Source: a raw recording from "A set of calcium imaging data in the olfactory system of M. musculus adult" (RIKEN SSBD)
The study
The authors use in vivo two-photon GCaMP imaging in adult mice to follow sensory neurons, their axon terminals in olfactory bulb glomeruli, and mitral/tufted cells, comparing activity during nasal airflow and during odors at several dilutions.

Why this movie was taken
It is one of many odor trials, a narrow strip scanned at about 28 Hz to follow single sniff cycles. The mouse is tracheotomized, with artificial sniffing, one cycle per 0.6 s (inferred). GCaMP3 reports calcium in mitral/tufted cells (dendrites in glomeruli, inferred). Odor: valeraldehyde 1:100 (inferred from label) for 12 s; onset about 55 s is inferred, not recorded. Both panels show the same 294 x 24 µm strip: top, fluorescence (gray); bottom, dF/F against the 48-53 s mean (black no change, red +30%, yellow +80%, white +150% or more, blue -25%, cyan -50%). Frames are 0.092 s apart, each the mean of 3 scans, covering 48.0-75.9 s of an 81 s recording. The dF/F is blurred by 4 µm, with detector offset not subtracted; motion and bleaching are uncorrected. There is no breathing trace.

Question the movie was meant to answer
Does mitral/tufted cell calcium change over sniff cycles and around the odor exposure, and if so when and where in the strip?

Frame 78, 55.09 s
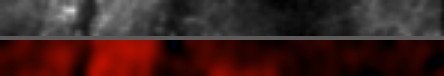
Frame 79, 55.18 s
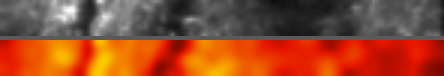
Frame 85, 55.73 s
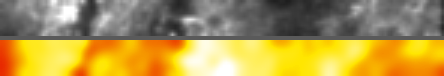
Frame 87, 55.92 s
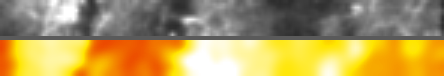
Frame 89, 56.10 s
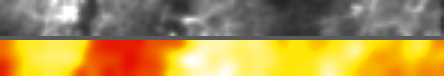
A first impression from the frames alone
The earliest-responding patch falls silent in odor, then becomes the strongest responder after it. Seen: this patch rises first (55.09 s) and is full near 65% by 55.3 s. It drops to or below baseline by 57.5 s and stays 5-10% below while both neighbors are driven. It is positive again by 70.28 s and grows sniff by sniff to 54% crests at 75.8 s, when the recording shown ends without a plateau. Its sniff swing goes from about 10 points at rest to 6 in odor and 36 after. Established: sensory neurons can enter depolarization block at high dose, and inhibition that scales with network activity can silence sensitive glomeruli. Inference: a very sensitive receptor leaves block as residual odor washes out. Release from inhibition is an alternative. So is a lasting gain in the airflow response, because the rebound could be to clean air rather than odor. Earlier notes say two sister trials repeat the rebound and the one labeled trial 1 does not, so trial order or delivered dose may matter.

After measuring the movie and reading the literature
Odor-silenced patch reawakens strongly after odor ends
In a mouse olfactory bulb, one patch of output-neuron dendrites reacts briefly to a strong odor and goes quiet while its neighbors keep responding; in three of four recordings it became the most active patch seconds after the odor stopped, for a reason these movies cannot settle.

What could not be tested comes first. No dose series, clean-air control, sensory-terminal imaging or inhibition block was available, and the likely source paper could not be opened. The cause of the event is therefore untested; what follows separates the seen from the guessed.

Seen: one patch of mitral/tufted dendrites, probably a glomerulus, peaks near 68% at odor onset, falls below baseline at 57.4 s and stays at a mean of -3 to -6% while its neighbors remain excited. After the odor it returns, grows with each sniff and crests at 53%, above every other patch measured. Its sniff swing is about 10 points at rest, 5 in odor and 34 late in the rebound. Peak and collapse occur in 4 of 4 movies of this field, the rebound in 3 of 4; the movie labeled trial 1 shows none by 75.9 s. Position and texture are stable and the change is local. Frame averaging and blur could not create it, though they can add neighbor light to the residual swing. The claim that this patch responds first is weak: in absolute terms the lead is 3-21 ms against the next patch printed, below one frame.

Sniff timing is the best clue to cause. In the first rebound sniffs the patch is earlier than at rest against three reference patches in 3 of 3 rebounding movies, which suggests residual odor rather than a plain gain in the airflow response. But windows hold about four sniffs, a neighbor shifts too, and late timing against R overlaps rest in 2 of 3.

Rebound delay is 2.4, 3.3 and 4.8 s in trials 5, 4 and 3 and absent in trial 1, in step with sustained neighbor dF/F. I first read this as dose. Rechecking weakens that: absolute odor brightness hardly changes across trials while resting brightness rises, and first peaks in R and in the patch do not follow. Resting swing and brightness of the patch rank the same way, so a slow change in state or airflow gain fits as well.

My leading guess, about 45%, is a sensitive glomerulus whose input collapses at high dose and is driven again by fading odor. Paired glutamate and calcium imaging favors an input-level cause of suppression in general. Network inhibition (25%) is backed by work on non-monotonic glomeruli and by neighbor L staying active while the patch is silent; lasting airflow gain or clean-air rebound is at 20%.

Nearest opened paper: PMC11908152, which reports weakening of sensitive glomeruli at high dose. Left as new, against the passages read, is the slow, early-timed rebound in this one patch.

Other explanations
1. Network inhibition and its release (about 25%). For: PMC11908152 links falling responses of sensitive glomeruli to inhibition that scales with excitation. L stays active while P is silent after odor (25, 19, 13% in trials 3, 4, 5; 33% in trial 1, with Far 47%; 67.5-69.5 s). Against: L stays active through the rebound too; R and RR are already off. Unimaged glomeruli cannot be excluded.

2. Lasting gain of the airflow response, or rebound to clean air (about 20%). For: P's rest swing rises with trial number (1.6, 8.1, 9.7, 12.9), as does its rest brightness (18.5, 23.2, 23.3, 26.7; a check, if the gray scale is shared); rebound delay follows this order as well as it follows odor dF/F. Late P-R timing overlaps rest in 2 of 3. Against: early rebound timing differs from rest against all three references in 3 of 3.

3. Odor delivery fault, such as a second valve event (about 4%). Against: neighbors switch off together at about 67.2 s while P's start varies by seconds.

4. Focus, motion, vessel or bleaching (about 3%). Against: stable position and texture, local sniff-locked change, repeats.

Remaining probability: mixtures or an unlisted cause.

'Below baseline' may be loss of resting activity rather than active inhibition: P's gray level at 60-67 s is similar in all trials (19.6, 21.0, 20.7, 22.3) while rest rises. In trial 3 rest also drifts down by 1.0%/s, so its dip is the least secure.

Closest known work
Passages, not whole papers, were opened.

Nearest opened: PMC11908152: mitral/tufted glomeruli that rise then fall with concentration, linked to sensitivity and inhibition; it calls this a smaller response, not rapid adaptation. Same: sensitive glomeruli weaken at high dose. Differs: within-exposure collapse and post-odor rebound not in the passages seen.

PMC8059884: higher concentration gives strongly adapting glomeruli, already in glutamate input. Differs: no post-odor rebound in the passages seen.

PMC3578271: juxtaglomerular OFF responses; rebound firing after inhibition in 4 of 7 neurons, with rapid resumption. Differs: cell type and delay.

PMC6397952: some mitral/tufted cells prefer concentration decrements. Differs: no silence followed by slow rebound in the passages seen.

PMC4585128: 30 s odor reduces later responses for minutes, attributed to sensory neurons. Opposite direction.

PMC9352350, PMC7335155: sensitivity maps and antagonism; not this in the passages seen. PMC5890244: sister-cell diversity; no offset finding in the passages seen.

Lecoq 2009 (PMC6666444) and Ghatpande and Reisert 2011 (PMC3098702) may be closer but were not available.

Left as new relative to what was read: in one field, a glomerulus-sized patch that peaks, collapses during odor and rebounds after seconds with sniff timing earlier than at rest (3 of 4 movies).

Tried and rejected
Motion, texture loss and duplicate frames as causes. Absolute sniff phase, because the clock fit leaves up to 2.0 deg/s drift; only within-window lags are used. Trial 1 rest timing of P (swing 1.6 points, undefined). The zero-crossing delay for trial 1 (67.24 s), because P had not yet fallen below zero there; the +5% criterion is used for all trials instead.

Corrections made on rechecking: the 69.2-71.6 s window of trial 3 (P swing 5.6) precedes its rebound and was replaced. Neighbor light is not excluded by P leading L: that holds in trials 4 and 5 only (-18 ms each; -1 ms in trial 3). The claim that delay reads out dose was cut back because absolute odor brightness does not follow the dF/F ranking.

